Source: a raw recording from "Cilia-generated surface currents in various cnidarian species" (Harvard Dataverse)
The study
The authors filmed live cnidarians of many groups (including corals, anemones, octocorals, hydrozoans and jellyfish) after applying fluorescent beads, to trace any water movement along the body surface. There are usually three specimens or colonies per species, with no recorded treatments or controls.

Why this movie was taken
It is one recording in that survey, of Exaiptasia diaphana specimen #3, a sea anemone (a solitary polyp with tentacles around an oral disc). A concentrated suspension of 63-75 µm beads was applied at an unrecorded time. Colour-camera video under red fluorescence lighting: beads are bright dots, clumps or clouds, and discs when out of focus. Tissue and background tints depend on the lighting; no tissue stain is recorded and cilia are not labelled. Orientation is unknown, and the animal may extend beyond the view. Single view, 300 frames 0.1335 s apart, from 2.0 to 41.9 s of a 75 s video (one frame in 4 kept, shrunk 1.50x, cropped); roughly 20 µm/pixel, uncertain. Beads can also move by sinking, leftover flow or the animal's movements, and can stick in mucus; whole-view shifts and focus or brightness changes can come from the camera or operator.

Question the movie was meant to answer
Do beads move along the animal's surface, and if so where, in which direction and how fast?

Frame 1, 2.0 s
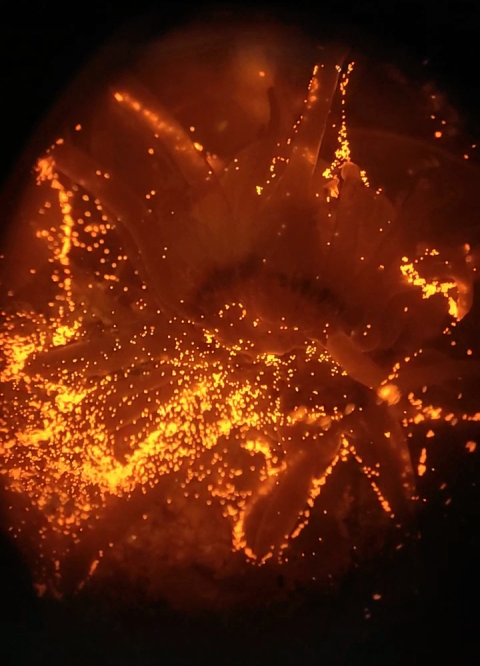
Exaiptasia is a soft polyp whose tentacles ring an oral disc with a slit-like mouth at its centre. In sea anemones generally, the outer epithelium carries motile cilia, mucus-secreting cells and stinging cells. In corals, their relatives, surface cilia are thought to feed and clean by carrying particles toward or away from the mouth [PMC7200650], while muscles bend the tentacles more slowly. The beads test whether such transport runs here, along which paths and how fast; the cilia themselves are too small to see.

The polyp is expanded, its tentacles splayed around a domed, lip-like fold that ends in a seam. That seam is the likelier mouth slit: fine striations fan out from it across the fold to a dark, ridged crescent, which probably marks the disc margin where tentacles arise. The surface is loaded unevenly: beads lie thickly over tentacles and disc margin on one side of the seam, while the region beyond the crescent is nearly bare. That could reflect where the suspension landed as easily as clearance by cilia. Beads also line several tentacle margins and collect in clumps and strings near some tips, probably held by mucus, although settling along edges could contribute. Scattered single beads on the fold are the best candidates for tracking, since one frame cannot show whether anything is moving.

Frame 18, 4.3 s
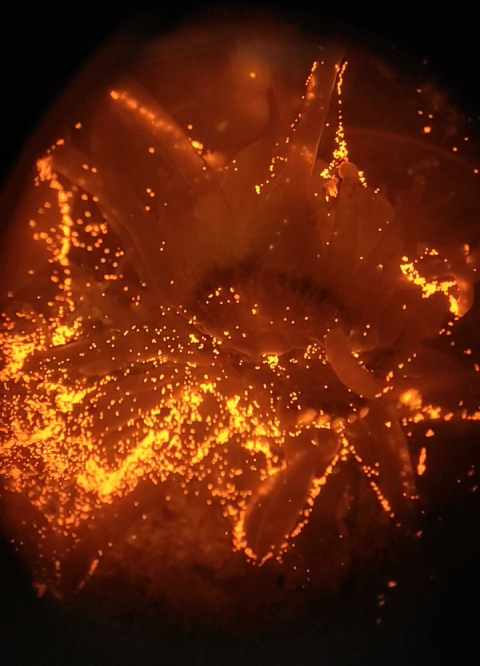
The anemone's surface now shows real transport, and it spreads outward from the seam in almost every loaded direction. On the lip-like fold, a loose arc of beads moves away from the seam toward the dark crescent by about 0.35 mm, near 0.15 mm/s, while the fold and crescent hold still. Across the seam, beads over the inner tentacle bases travel the other way at 0.13-0.15 mm/s, and the dense layer beyond follows at about 0.1 mm/s, opening barer tissue between the bases. Nearly all moving beads around the disc head away from the seam. That fan argues against camera motion, a single current or tissue sliding one way. It fits cilia beating outward from the mouth over the disc.

Beads at the fold's opposite end move only about half as fast. Free beads beyond the tentacles drift at a similar speed in roughly the arc's direction, so background flow may help the arc; it cannot explain the opposite sectors. The short tentacle beside the fold bends more strongly, probably by muscle contraction, and a bead clump near its tip moves away outward. Clusters on most other tentacles stay in place, consistent with mucus holding them.

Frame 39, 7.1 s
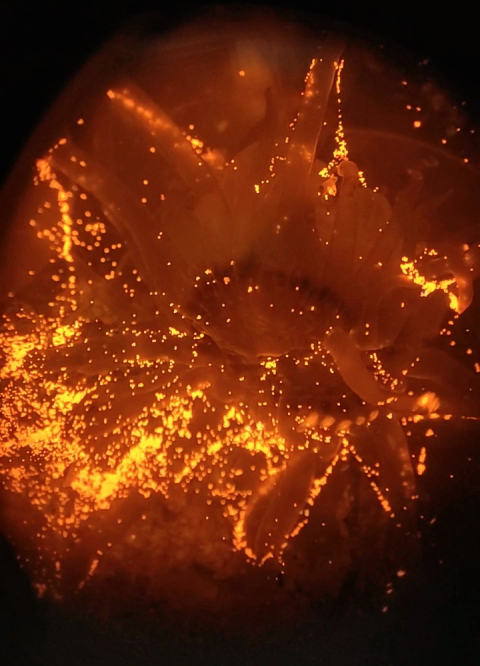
The anemone keeps carrying beads outward from the seam, now more clearly relative to its own tissue. On the lip-like fold, the beads advance another 0.45 mm or so, about 0.15 mm/s, and the leading ones reach the dark ridged crescent, while the fold's edge and the clump stuck to it barely move. The arc also loosens as beads travel unequally, which weakens the stretching or rolling explanation and favours ciliary transport. The front beads remain visible over the ridges.

Beside the fold, a small bead cluster slides steadily outward along the tentacle bases at a similar speed. Across the seam, beads run outward in the opposite direction at about 0.13 mm/s, and near the short tentacle another cluster emerges from behind its shaft and spreads outward. The thick mats farther out lag, probably because mucus binds them, and the bare strip behind the moving beads widens. Courses that diverge from one line suggest outward-beating ciliary tracts all round the mouth. Free beads outside the tentacles drift almost as fast, so ambient flow may still add to the sectors that share its direction. The short tentacle changes posture only slightly.

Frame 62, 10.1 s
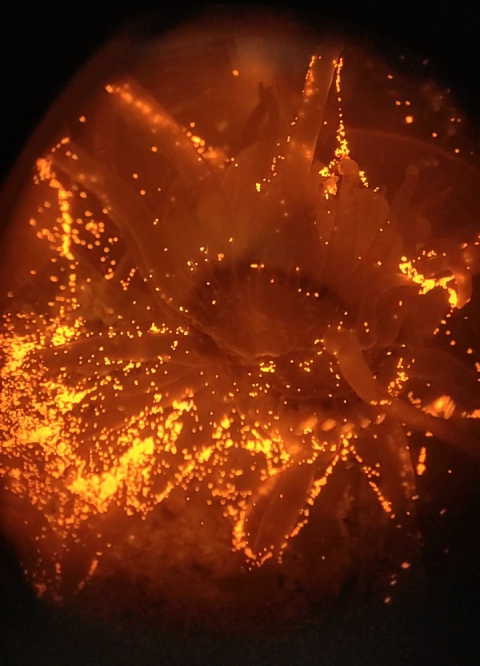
The anemone is clearing the lip-like fold by carrying beads right across it. The loose bead arc travels another 0.45 mm or so, still near 0.15 mm/s. Its front passes over the dark ridges toward the tentacle bases beyond, leaving the fold largely bare, while the ridges and lip barely move. Rolling tissue therefore fits poorly, and cilia driving water or mucus over the epithelium remain the likeliest cause.

The beads cross the crescent visibly without being swallowed, as expected if it is the disc margin and the mouth lies at the seam, where a clump still stays put. Beads leave both sides of that seam: the small cluster beside it slides outward at about 0.13 mm/s, and the nearest mat follows at roughly 0.08 mm/s. Near the short tentacle, the cluster that emerged from behind it draws out into an outward-trailing string. Outward cleaning of the disc would explain all these courses, though ambient flow could add to some. Separately, a tentacle beside the fold swings, probably by muscle contraction, shifting its attached beads.

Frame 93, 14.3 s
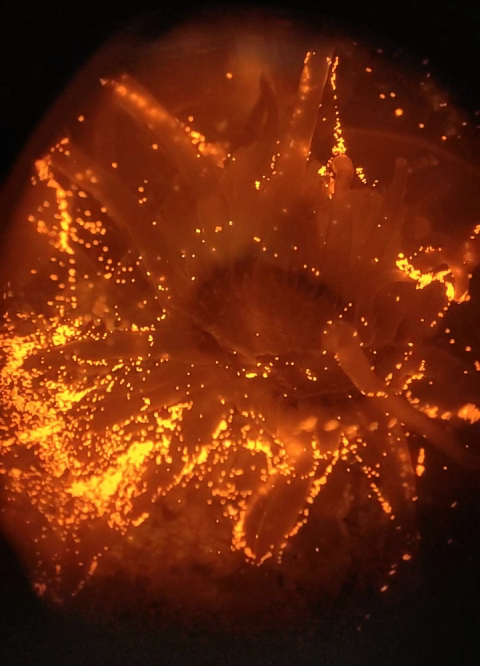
The anemone's disc now looks like it is being cleaned outward on several fronts. The loose bead arc has cleared most of the dark ridges and continues toward the tentacle bases, about 0.45 mm in this interval. It has slowed to about 0.11 mm/s, perhaps because ciliary transport weakens toward the tentacle bases or mucus begins to hold the beads. Free beads beyond the tentacles drift about as fast and partly the same way, so the arc alone no longer separates cilia from ambient flow. The stronger evidence is the divergence of other sectors, which one current does not easily explain.

The clump under the lip no longer stays put: it loosens and shifts away from the lip at about 0.1 mm/s, possibly because mucus is giving way. The small cluster beside the fold also slows to roughly that speed as it nears the bead mats. Beside the bent tentacle, a cluster opens further into an outward-trailing string and a larger clump moves outward, but tentacle movement could contribute. Beads leaving both sides of the lip fit outward rejection rather than feeding; no swallowing is visible.

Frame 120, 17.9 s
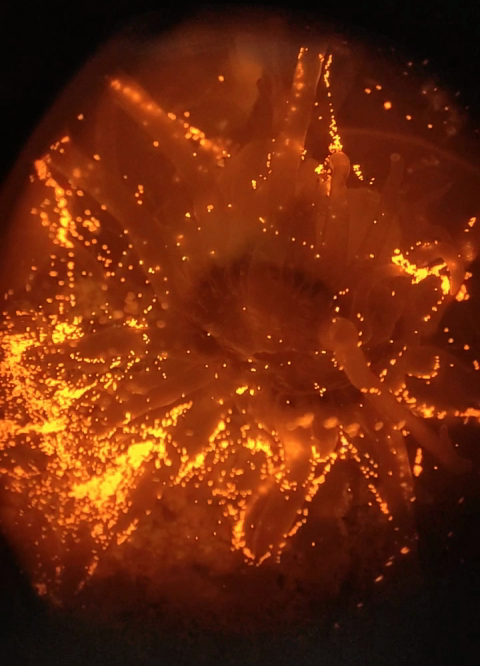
The anemone is still moving beads away from both sides of the lip, in the same radial pattern. The loose arc has left the dark ridges almost bare. It has spread over the tentacle bases beyond, advancing about 0.4 mm at roughly 0.1 mm/s, more than the slight shift of the nearby tentacles.

Beneath the lip, two bead clumps move outward along diverging courses, each by about 0.3 mm, near 0.1 mm/s. A single ambient current or rigid tissue shift would not readily separate them, so outward ciliary beating on neighbouring sectors is the likelier cause. Single sharp beads leave the lip faster, at about 0.15-0.18 mm/s, perhaps because no mucus clump loads them. This supports an opening near the lip, though none is visible.

The thick mats farther out barely advance, probably because mucus holds them, so clearance is so far largely confined to the disc and inner tentacle bases. Near the mats, a few blurred beads, probably suspended above the tissue, have begun to drift the other way, toward the disc, at about 0.16 mm/s. Free beads beyond the tentacles still drift, and background flow may add to the arc's motion.

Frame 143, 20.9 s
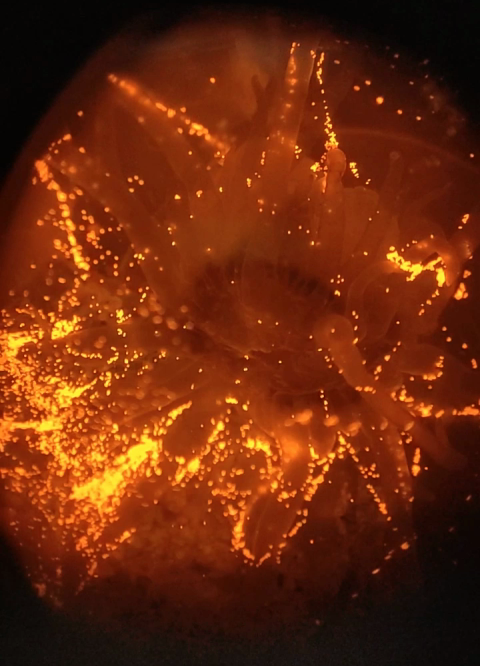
The anemone is still carrying surface beads outward, and more beads at another depth now move the opposite way. Toward the thick mats, a sharply focused cluster slides outward by about 0.3 mm (roughly 0.1 mm/s) and single sharp beads run outward at up to about 0.2 mm/s. Nearby blurred beads drift toward the disc at about 0.13-0.19 mm/s. These blurred beads are probably suspended above the tentacles. Such shear fits cilia driving water or mucus outward along the epithelium while water above flows inward to replace it, but a separate ambient current overhead could also produce it.

Past the ridges, the loose beads advance another 0.35 mm or so, though neighbouring tentacles shift about 0.1 mm the same way, so net surface transport is slower. The two clumps from beneath the lip keep diverging outward at about 0.09 mm/s; one spreads into a short string, perhaps as its mucus stretches.

At about 20 s, a bead string on a tentacle beyond the mats straightens and extends discward within under a second. That speed suggests tentacle flexing rather than ciliary transport.

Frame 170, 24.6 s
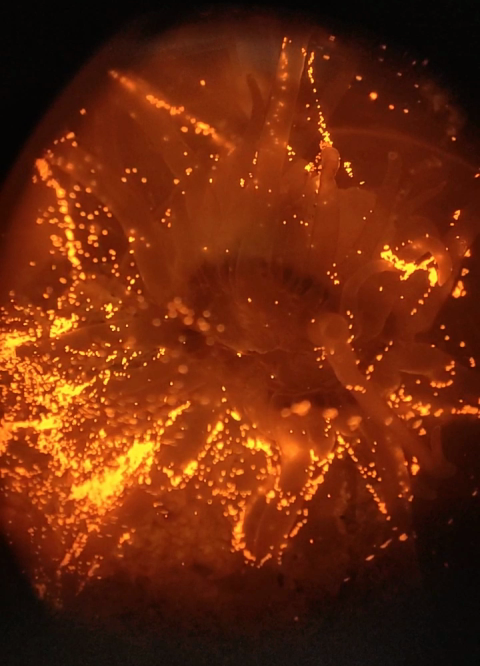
The anemone's two-layer transport persists, with the inward layer now reaching the disc. Blurred beads, probably suspended above the tissue, travel about 0.6 mm discward (roughly 0.16 mm/s) and gather over the dark hollow at one end of the lip. If the lip is the mouth slit, that end is where a siphonoglyph, the groove that controls water currents inside the polyp, could lie [PMC8419960], but none is resolved. The beads stay blurred, so neither landing nor swallowing is shown. The sharp cluster beneath moves slightly the other way, at about 0.06 mm/s, and the lip sways about 0.1 mm in nearly the same direction, so that outward motion is weak evidence.

Clearer surface transport comes from single sharp beads crossing the fold and ridges away from the lip at about 0.1-0.18 mm/s, exceeding that sway. This early route therefore still works after the main arc has gone, consistent with continuing ciliary beating. Below the lip, one small string slips about 0.45 mm farther outward, passing beneath a row of blurred clumps that moves about 0.2 mm toward the lip. Shear thus appears on this side too, though a raised tentacle or mucus strand could carry the clumps. Thick mats remain anchored, probably by mucus.

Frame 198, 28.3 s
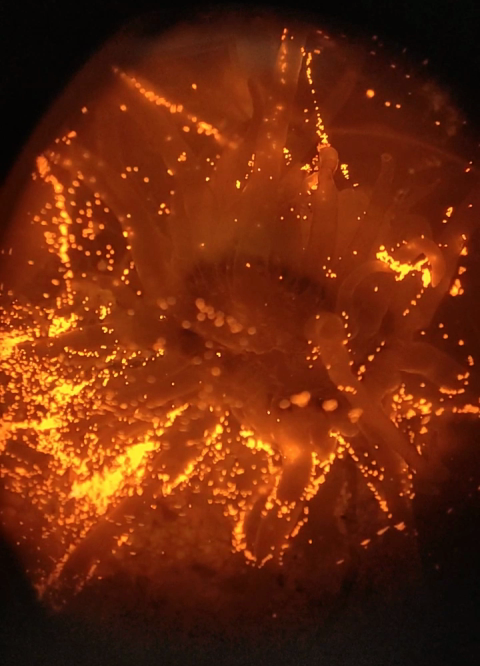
The anemone now shows its clearest shear: surface beads and suspended beads move past each other in opposite directions. The blurred group crosses the dark hollow and travels about 0.6 mm over the lip-like fold, at roughly 0.16 mm/s. Beneath it, a sharp bead pair slips about 0.4 mm the other way along the lip edge, near 0.11 mm/s, while lip and hollow move by only about 0.1 mm at most. Lip sway therefore cannot explain this opposition, which fits cilia moving water or mucus over the epithelium. The beads overhead neither land nor stop at the hollow, so their path may reflect a separate ambient current rather than inflow to the mouth. The blurred clumps on the lip's other side do keep creeping lipward, by about 0.2 mm, at only 0.05 mm/s.

Across the fold and ridges, individual sharp beads continue outward at about 0.11-0.19 mm/s. They pass neighbours that stay almost fixed, probably stuck in mucus, so tissue movement contributes little there. The sharp cluster near the hollow has stalled and the thick mats remain anchored; clearance is continuous but patchy.

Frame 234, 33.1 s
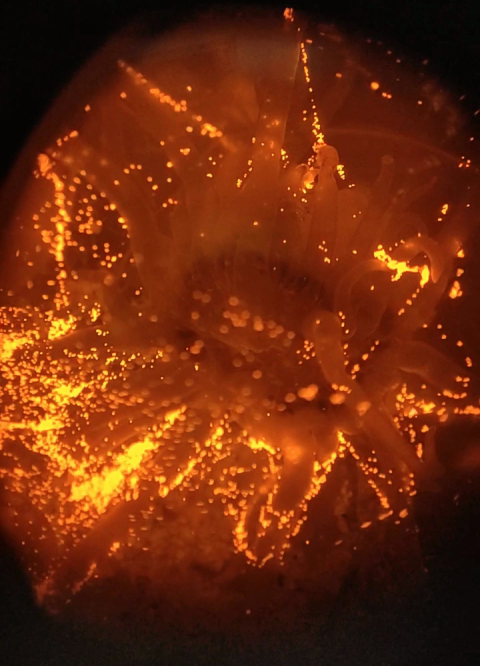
The anemone's two-layer transport continues, but the overhead layer now looks less like flow feeding the mouth. Blurred beads, probably suspended, pass over the dark hollow and travel about 0.7 mm across the lip-like fold at a steady 0.15 mm/s. More follow from above the mats, spreading over much of the disc without visibly turning, landing or disappearing. A broad one-way sheet suits a current crossing overhead at least as well as cilia-driven replacement flow. Free beads beyond the far tentacles drift another way, however, so one uniform current across the whole view does not fit either.

Beneath that stream, the sharp pair slips a further 0.5 mm or so the other way, leaving the lip edge at about 0.11 mm/s, and sharp beads beyond the fold still run outward at 0.15-0.18 mm/s. This persistence against the overhead flow still supports ciliary transport close to the epithelium. Tissue and thick mats hardly shift, the mats probably held by mucus. The blurred clumps on the lip's other side drift about 0.2 mm obliquely, partly with the overhead stream and partly toward the lip. They say nothing for surface rejection and hint only weakly at inflow there.

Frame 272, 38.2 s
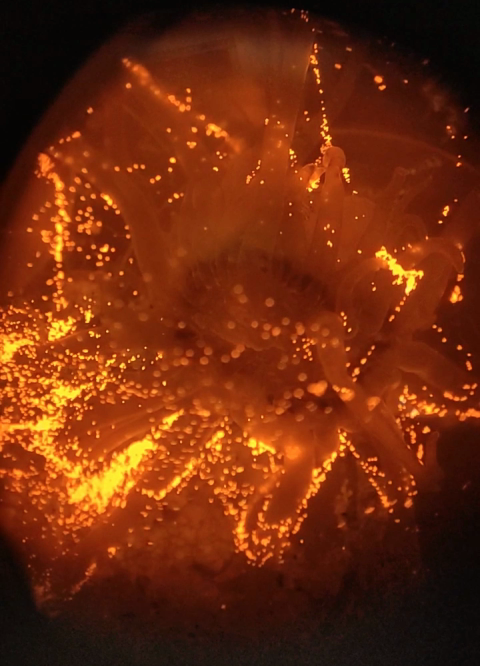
The anemone still has transport running in opposite directions at different depths, with no sign of feeding. The leading sharp bead of the pair near the lip runs obliquely outward toward the bead-laden tentacle bases, covering about 0.7 mm at roughly 0.14 mm/s. Nearby tissue and mats scarcely shift, so cilia pushing water or mucus along the epithelium remain the likeliest driver.

Above it, the blurred suspended beads cross another 0.75 mm or so the other way at about 0.15 mm/s. Their group loosens as it reaches the short tentacle beside the fold, while the sharp cluster next to that tentacle stays put, probably held by mucus. None visibly lands, which still suits a passing current at least as well as inflow. The blurred clumps below the lip creep about 0.2 mm obliquely lipward and along the stream, far more slowly than it, as if held in a mucus strand or on a raised tentacle.

Separately, a curled tentacle farther out changes posture within the first second, reshaping its attached bead mass; that quick shift suggests muscle, not cilia.

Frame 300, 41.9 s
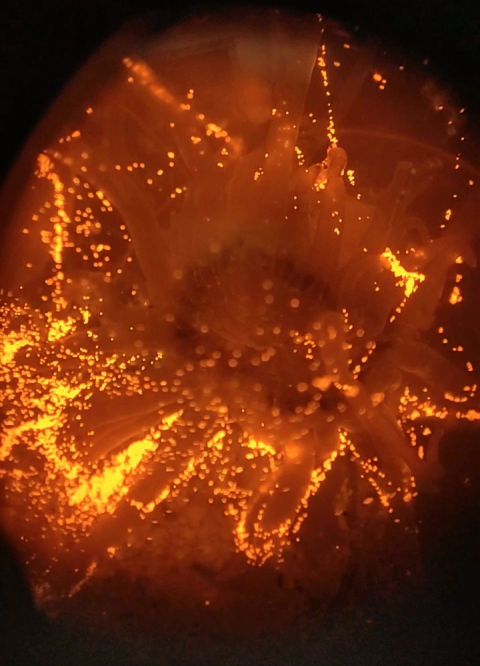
The anemone ends the recording much as it was: overhead water keeps moving while most beads on its tentacles stay trapped. Blurred, probably suspended beads cross the lip-like fold by about 0.5 mm, near 0.14 mm/s, and the front ones now overlie the short tentacle. They pass over it without visible capture, and the sharp cluster beside it barely moves. This continued one-way passage favours a current crossing overhead over inflow feeding the mouth, though cilia elsewhere on the animal could help drive it. The blurred clumps below the lip shift only about 0.15 mm, obliquely lipward and along the stream.

Beyond the ridges, tentacles and their attached bead strings sway together by about 0.1 mm, and a few sharp beads there move 0.3-0.4 mm outward. On the opposite side, the outer end of one mat swings by about 0.4 mm, mostly late in the interval, probably as its tentacle bends.

Over the whole movie, the early radial spread of beads away from the seam and the later countermoving sharp beads remain the best evidence for ciliary surface transport, at about 0.1-0.2 mm/s. Outward rejection is likely but unproven, and no swallowing was visible.

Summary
*Exaiptasia* probably cleans its oral surface with ciliated epithelium and mucus, while muscles move its tentacles. At 2.0 s, beads lay thickly over the tentacle bases and disc on one side. During the first 8 s, nearly all moving beads near the disc travelled away from a seam at the edge of the lip-like fold, fanning out in several directions. That divergence makes the seam the likelier mouth slit. By 10.1 s a loose bead arc had crossed the fold, largely baring it, and by about 18 s it had passed the dark ridges, probably the disc margin, onto the tentacle bases. Beads across the seam moved the opposite way, and two clumps diverged outward, a pattern suggesting rejection. Thick mats and tentacle-edge strings mostly stayed, probably held by mucus.

From about 14 s, blurred, probably suspended beads drifted toward the disc from above the mats. At 28.3 s they lay over the fold while sharp beads beneath countermoved. By 41.9 s they had spread across the disc and reached the short tentacle, without visible capture. Tentacles bent intermittently, some quickly enough to suggest muscle. The mouth was never seen open, and no swallowing was visible.

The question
Largely answered. Beads do move close to the surface, outward from the seam toward the tentacle bases, at roughly 0.1-0.2 mm/s: typically 0.15 mm/s early and nearer 0.1 mm/s after 10 s (scale uncertain). The best evidence is the radial spread over nearly still tissue (2.0-10.1 s) and sharp beads moving against the overhead stream (28.3-38.2 s). Background drift shares the early arc's direction and rivals its speed, so it may have helped the arc; it cannot explain the opposite sectors. Beads spread outward in the same way early in the recordings of specimens 1 and 2, which supports a property of the animal rather than one chance current, although specimen 2 looks so similar that it may be the same polyp. Most mats and beads along the tentacles show little net transport beyond tentacle movement. Cilia are the likeliest driver but are unseen, and no recording has arrested cilia. The later blurred stream does not establish surface transport.

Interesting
1. Near-surface and suspended beads passed in opposite directions (clearest at 28.3-38.2 s). Cilia could drive outward flow with a return above: in black corals, ciliary flow moves up to the mouth and then out toward the tentacles [PMC13319206]. But this stream crossed the disc one way, as it also did in specimen 2's recording, so an independent overhead current may fit better. The opposition is fairly certain, its cause is not. Depth-resolved tracking in still water, with reversible ciliary arrest by orthovanadate as used on corals [PMC7200650], would separate these.

2. The fold cleared within about 8 s, while nearby mats persisted for 40 s. Ciliary transport may falter where mucus, or discharged stinging cells, bind beads. I am confident of the patchiness, less of the mechanism. Staining mucus, imaging cilia and repeating at low bead density would test it.

3. Beads left the seam, the likely mouth, without visible swallowing or coordinated tentacle transfer to it. The polyp may treat inert beads as debris and reject them. This is tentative, because the mouth is not seen open and the record is short. Comparing plain beads with food-extract-coated beads, then checking the gut for beads, would test whether chemical cues switch rejection to feeding.

